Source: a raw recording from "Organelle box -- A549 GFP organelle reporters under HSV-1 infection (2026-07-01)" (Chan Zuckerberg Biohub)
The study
Live A549 human lung adenocarcinoma cells, each well carrying one GFP-tagged organelle marker, are filmed uninfected or infected with mCherry-tagged herpes simplex virus 1 (HSV-1) at MOI 3, on an Andor Dragonfly spinning-disk confocal.

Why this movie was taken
It is one uninfected control field (well A4) for the ACTB marker, which has 9 control fields and 16 infected ones (well B4). Nobody chose it for what it shows. Four panels show the same field. Top left: GFP-tagged ACTB (actin cytoskeleton), a maximum projection that may not span the cells' whole depth. Top right: label-free phase reconstructed from brightfield, one plane. Bottom left: the virus's mCherry channel, one plane; no virus was added to this well. Bottom right: Hoechst (DNA), one plane. There are only 7 frames, 3 h apart, at 0 to 18 h after virus was added to the infected wells, so cells can move, divide or detach unseen between frames. Scale 0.351 µm per pixel. Contrast is fixed across this marker's movies; fluorescence has gamma 0.7, and the brightest parts can saturate. Bleaching, drift and focus are uncorrected. Fields of one well may overlap and are not independent replicates.

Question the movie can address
Without virus, what happens over 18 h to the cells' number, shape, ACTB signal and nuclei, as a baseline for the infected well?

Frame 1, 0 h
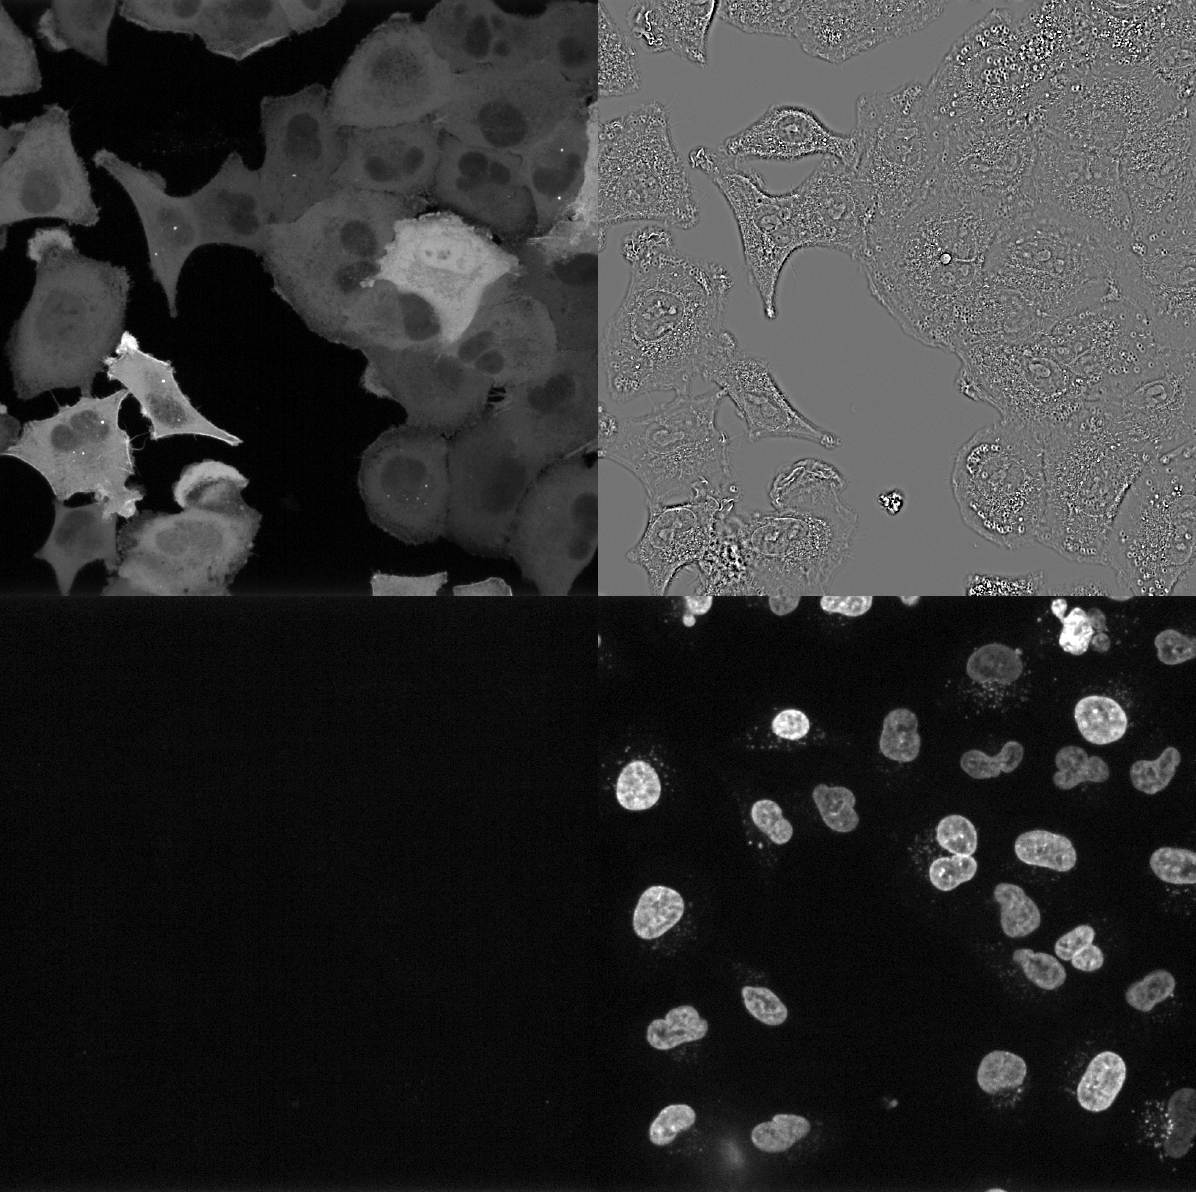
These A549 cells are lung carcinoma epithelial cells, and beta-actin (ACTB) cycles in them between a soluble monomer pool and filaments that build the cortex, protrusions and contacts. Filament growth at the margin pushes membrane forward, while the cortex and adhesions hold the cell spread. The infected wells ask how HSV-1 disturbs this shape and the nucleus where it replicates; this well shows what the cells do without it.

At the start the cells are spread and mostly healthy, with a cohesive sheet on one side and more separate, angular cells around open substrate. GFP-ACTB is mostly diffuse in the cytoplasm and dimmer over nuclei, as expected if much of it is monomer, but it concentrates in ruffle-like caps and thin spikes at some free edges. Its level varies widely: one slender cell visible in phase has almost none, so part of the ACTB-dark area is cell, not bare substrate. The brightest cell has slightly more over its nucleus than its cytoplasm, sparing nucleoli. Actin is known to shuttle through importin-9 and exportin-6 (PMC6694222), so overexpression may shift that balance.

The field holds a little over 30 nuclei, with no clear mitotic figure; many are lobed or paired, so abnormal nuclear shape already exists without virus. At the sheet's upper margin, a spread cell has a very bright, budded nucleus beside two dim, micronucleus-like bodies. A granular clump without its own ACTB signal, holding blurred Hoechst, lies against cells at the lower margin, probably a dead cell or debris above the DNA plane. Faint Hoechst puncta beside several nuclei may be dye held in lysosomes. The mCherry channel is essentially empty.

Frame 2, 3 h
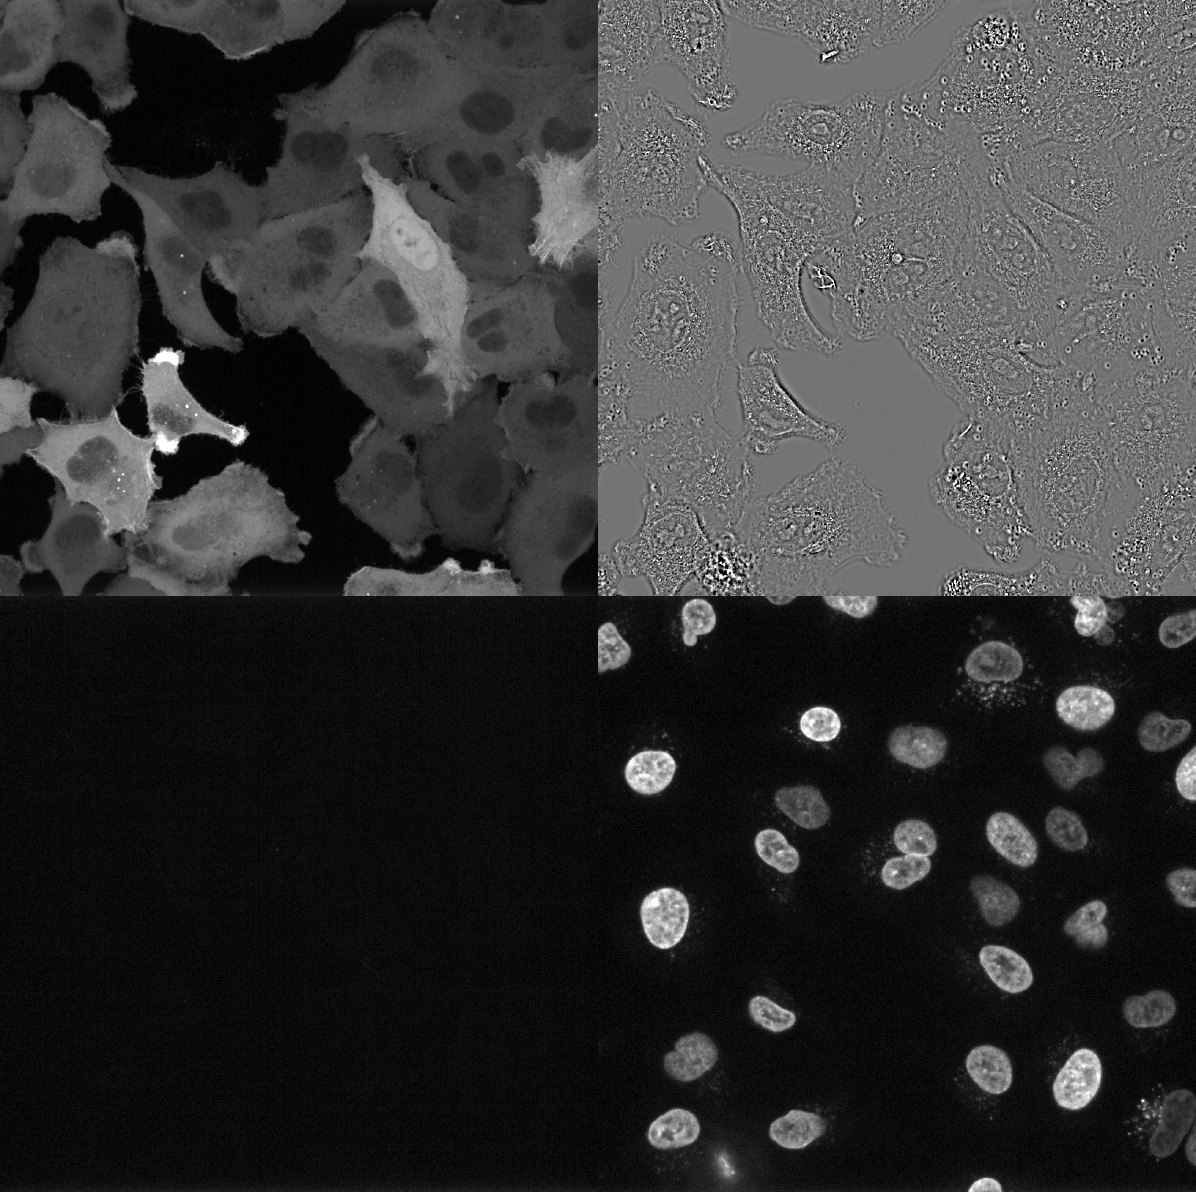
Uninfected cells are crawling, spreading and regaining contacts, with probable actin turnover letting each margin extend or retract. The cell with the large folded ACTB cap has traded it for a broad, thin skirt over the substrate, and the slender cell with almost no GFP-ACTB has widened against the sheet, narrowing the open space. The brightest cell within the sheet has changed from broad to a long spindle overlapping dimmer neighbours, while the small bright cell now concentrates ACTB at its corners.

Several notched nuclei have become smooth ovals. Spreading can tighten the nuclear envelope, which may explain this, though rotation through the single Hoechst plane could also hide lobes; either way, those shapes were not progressive damage. The budded nucleus at the upper margin persists with its two micronucleus-like bodies, and its cell is still spread, so this odd nucleus probably belongs to a living cell. The granular clump at the lower margin is still there, with brighter, irregular DNA and no ACTB of its own, which fits a dead cell. Nuclear number stays in the low 30s with no clear mitotic figure, and the mCherry channel remains empty.

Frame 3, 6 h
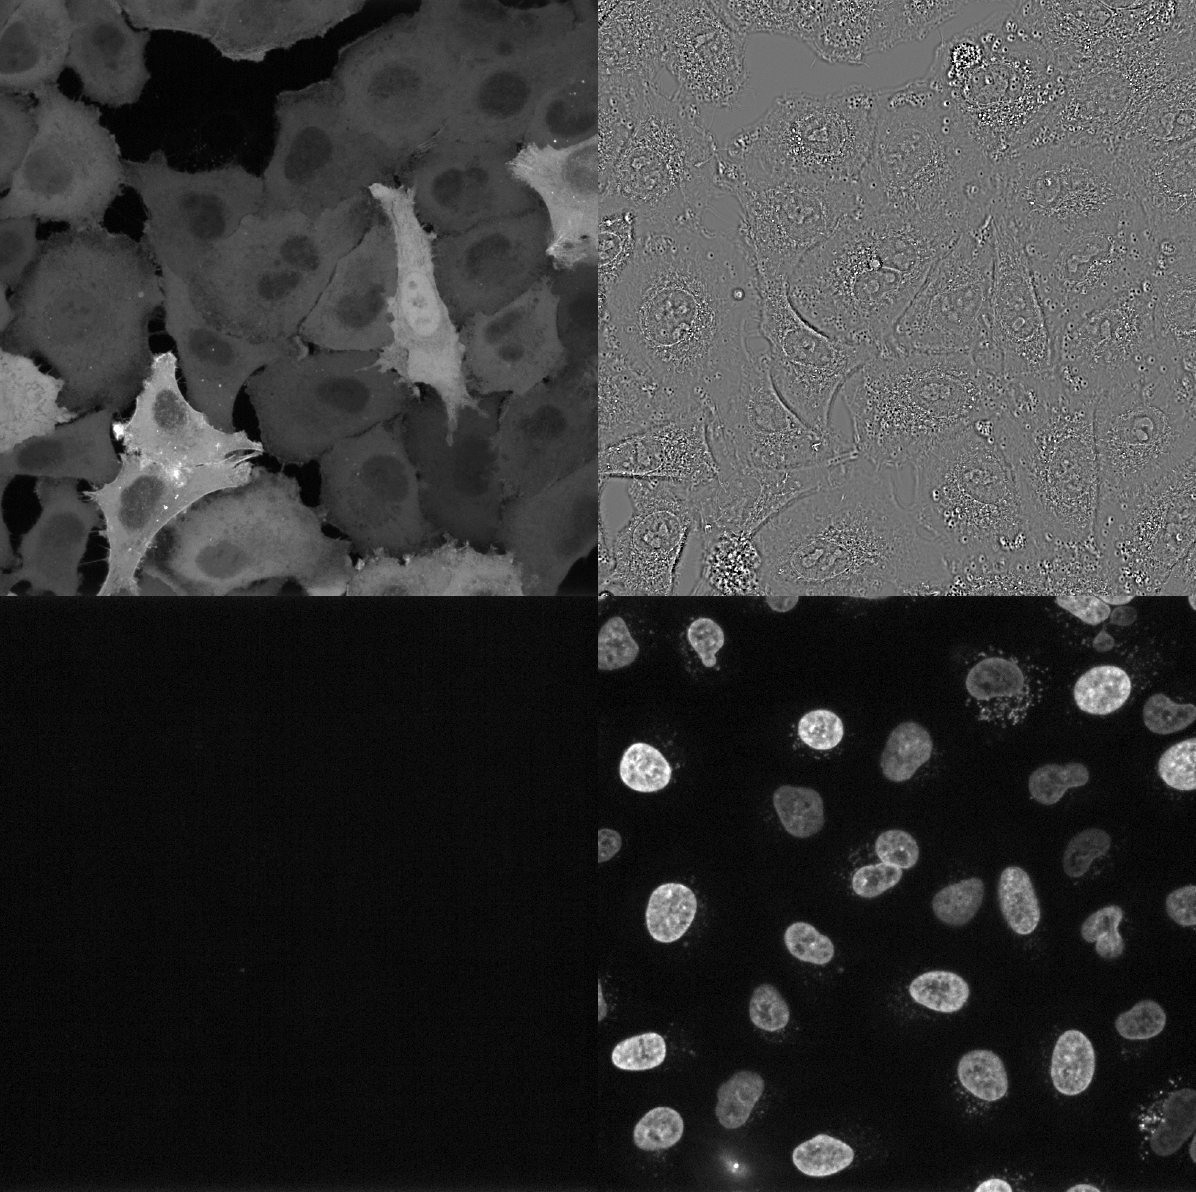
The uninfected cells are closing the sheet mainly by spreading and crawling: the central opening has shrunk to small gaps between margins that now touch or overlap, and no clear mitotic figure is visible. An upper opening remains, but the slender cell with almost no GFP-ACTB has spread across part of it, so phase shows less bare substrate than ACTB suggests. The few extra nuclei lie along the field edge and probably moved in. The small bright cell has given up its ACTB-rich corners and spread against its larger bright neighbour, with ACTB patches where they meet or overlap, probably actin redeployed from free edges to contact. The spindle cell stays elongated, its nucleus still brighter in ACTB than its cytoplasm.

Nuclear shape changes both ways: the small bright cell's bean-shaped nucleus is now oval, while an oval one within the sheet has become notched. This favours reversible deformation or rotation over a general smoothing. The closely paired nuclei stay together, probably in one binucleate cell.

The two micronucleus-like bodies at the upper margin persist beside a well-textured nucleus, and the probable dead clump at the lower margin persists too. The mCherry channel shows no infection.

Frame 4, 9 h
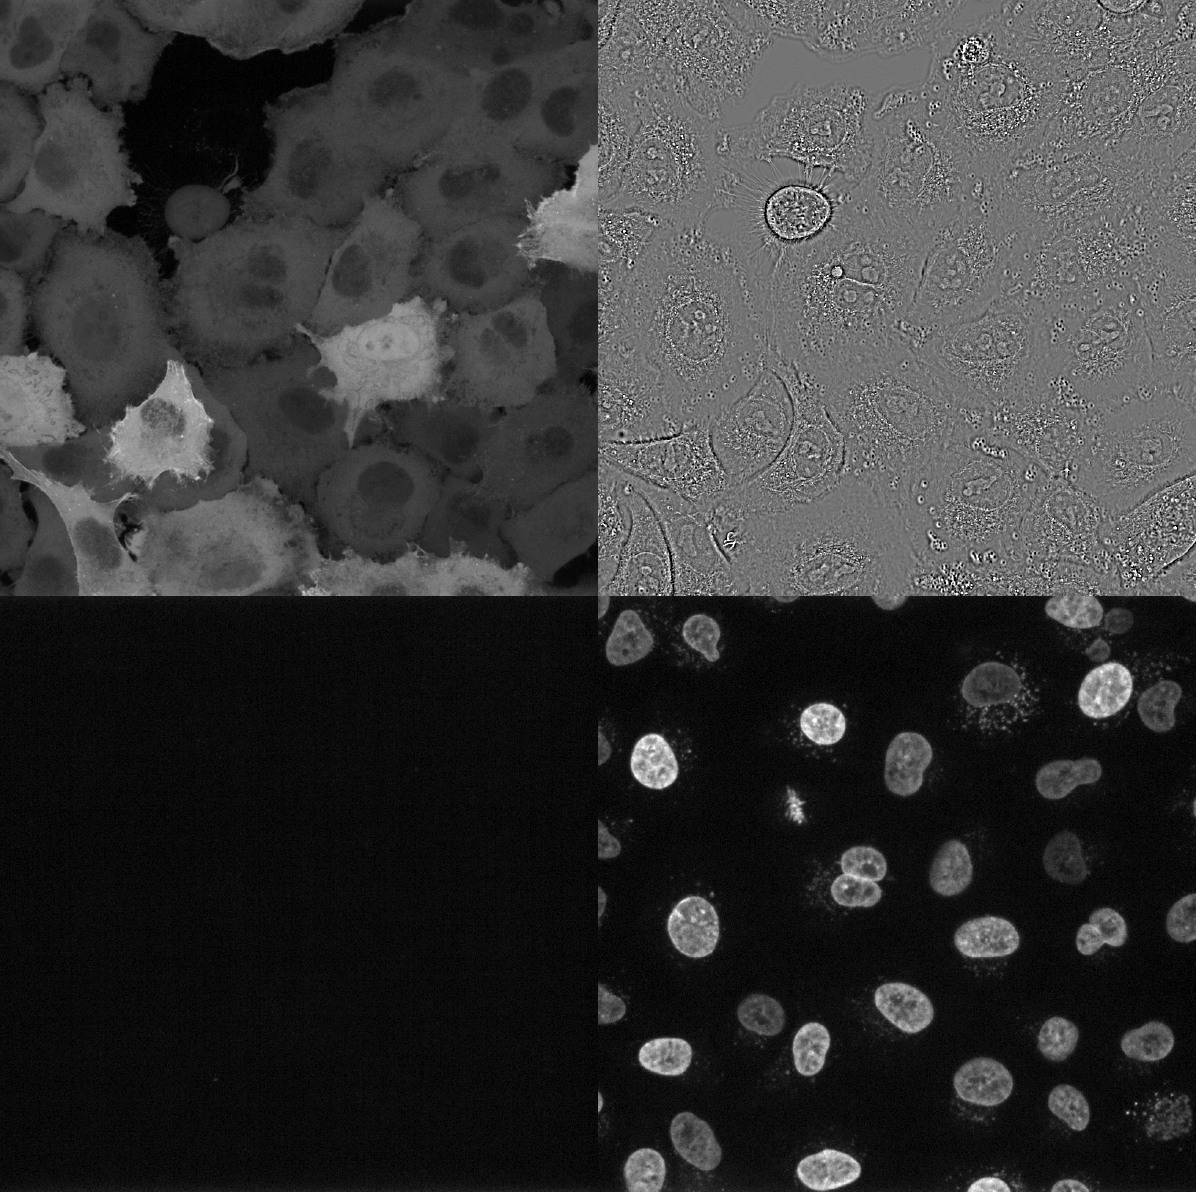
These uninfected cells are now dividing as well as crawling. One cell at the lower edge of the opening has rounded up in mitosis: its oval nucleus has become a compact chromosome plate, probably metaphase seen edge-on, and GFP-ACTB now fills the cell without a nuclear shadow, as expected once the envelope breaks down. Its withdrawing margin leaves thin retraction fibres and re-exposes substrate. A second cell, near the lower side margin, is probably entering mitosis while still flat: its dim nucleus has turned into speckled, condensing chromatin, and ACTB has evened out across it. Toward the sheet's lower side, two smaller nuclei now occupy the place of one large oval nucleus, probably a division completed between frames.

The bright spindle cell has broadened into a spiky polygon and its nucleus has turned crosswise, so elongation was temporary. The small bright cell and its larger neighbour have separated and their shared ACTB patches are gone, arguing against a stable junction; the larger cell now stretches into a long tail. The probable dead clump at the lower margin has gone, likely detached or carried away. The paired nuclei persist, and the mCherry channel remains empty.

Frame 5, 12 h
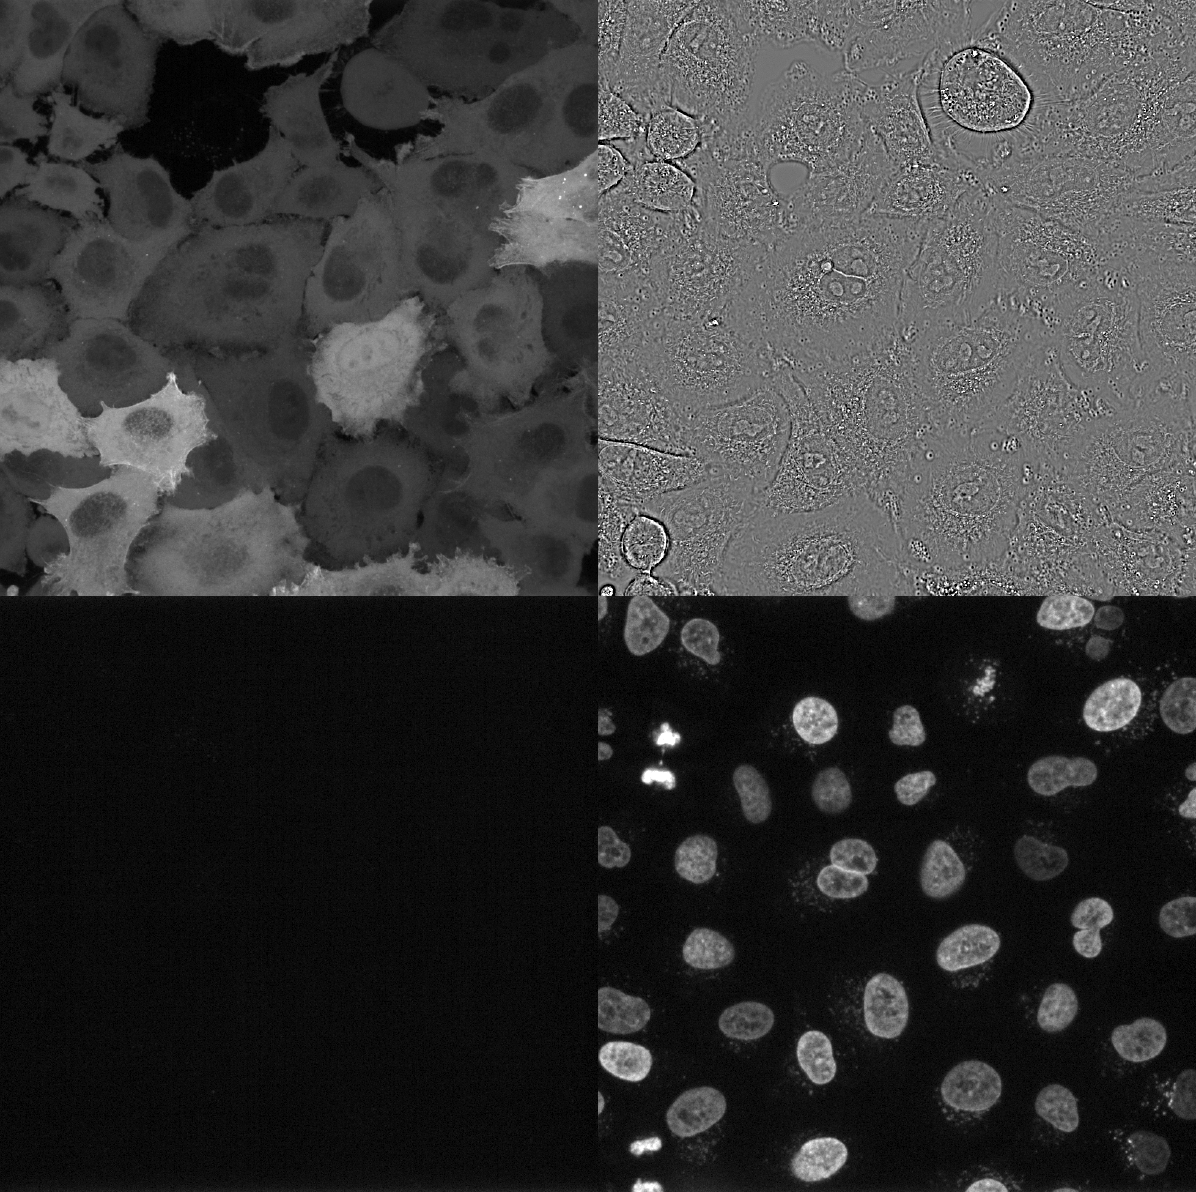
The uninfected cells are dividing in a burst: nuclei have risen from the high 30s to the high 40s in one interval, so proliferation now dominates the baseline. The metaphase cell has finished: two small daughters with re-formed nuclei have reattached and spread across its site. The speckled nucleus near the lower side margin has probably divided too, leaving two smooth nuclei that both carry Hoechst puncta and again exclude ACTB. Two large interphase nuclei, one beside the opening and one farther down the sheet, have each been replaced by a smaller pair, so whole mitoses probably fit between frames.

Two other cells are caught separating, each with paired, very compact chromatin masses. In the lower pair, phase shows two round bodies joined by a narrow neck. In the upper pair, GFP-ACTB marks two separate bodies whose spiky margins are probably already spreading, so furrowing is well advanced or done, probably driven by an actomyosin ring; a thin DNA strand with a dot still links the masses, suggesting a chromatin bridge or lagging fragment. A third cell, at the upper margin, has rounded up with irregular condensed chromosomes, probably prometaphase. Its earlier Hoechst puncta therefore did not prevent mitotic entry.

The long-tailed cell has shortened and again touches its small bright neighbour. The joined nuclei persist, and the mCherry channel remains empty.

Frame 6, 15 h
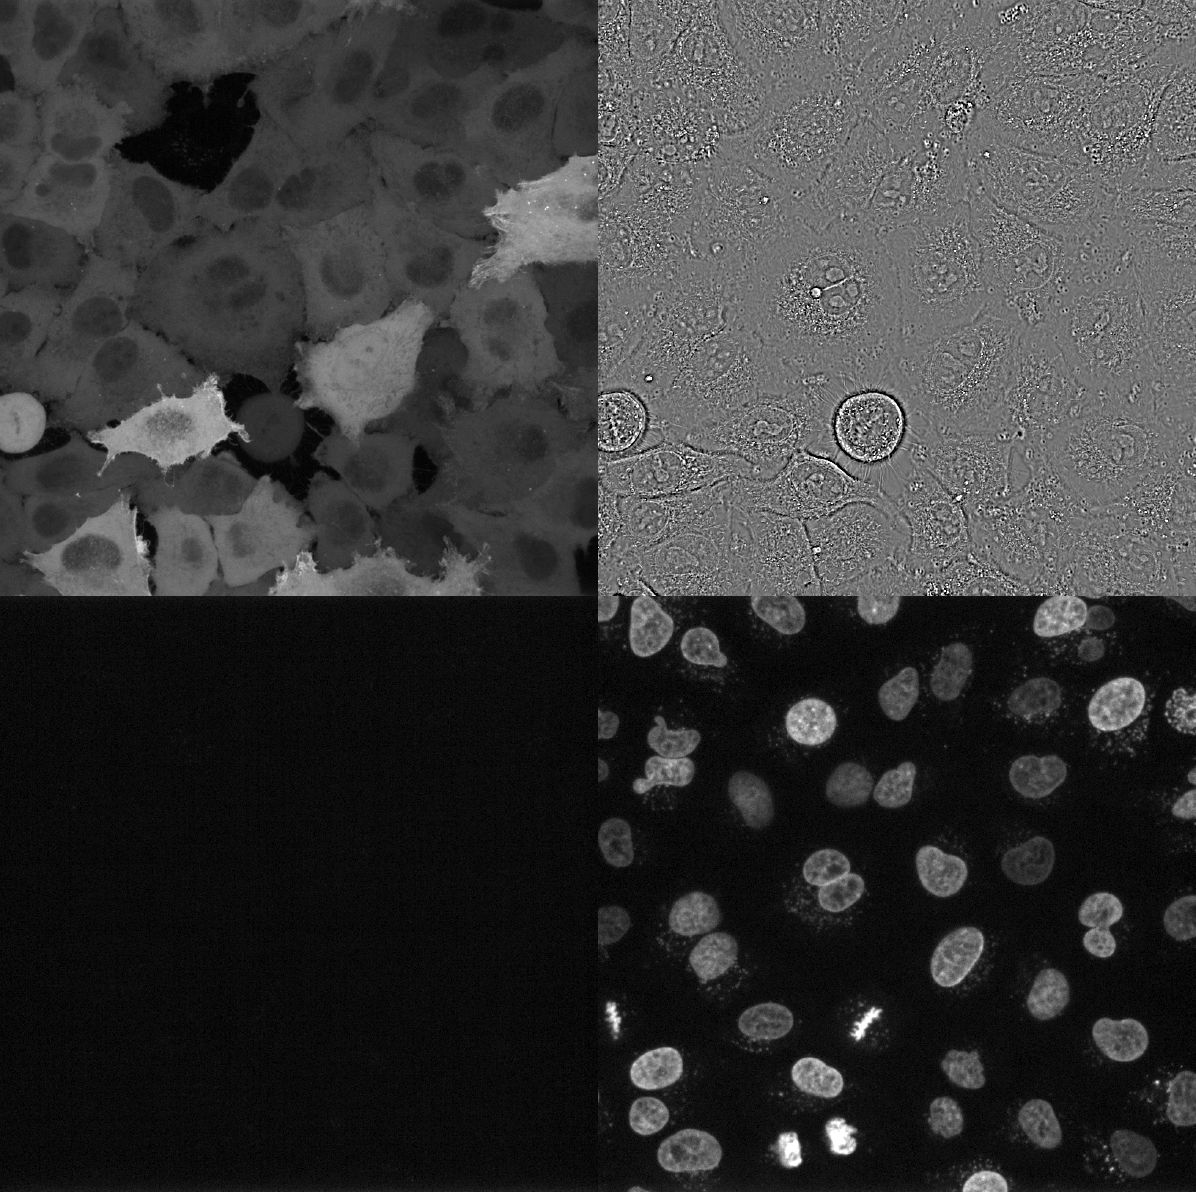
The division burst continues and mostly succeeds: the prometaphase cell at the upper margin has been replaced by two well-separated, dimmer nuclei, both with Hoechst puncta nearby. A large nucleus low in the sheet has become a smaller pair, with two cells outlined by GFP-ACTB. The broad bright cell at the lower edge has also split; its daughters are spreading while their chromatin is still compact, so cortical re-expansion is running ahead of nuclear decondensation.

Two more cells are rounded with edge-on metaphase plates. Around the dimmer one, radiating retraction fibres and newly exposed substrate show how mitosis temporarily reopens the sheet. At the side margin another nucleus is condensing into coarse speckles while its ACTB shadow fades, probably late prophase. The original upper opening has closed in phase: the large ACTB-dark patch that remains there is occupied by the cell with almost no GFP-ACTB, which still has a smooth interphase nucleus.

The pair once linked by a DNA strand has formed two nuclei, but both are misshapen, one with a tail and one with a bud. Imperfect segregation may explain this, so virus-free division can probably generate abnormal nuclei. The joined nuclei persist, total nuclei now number about 50, and mCherry remains empty.

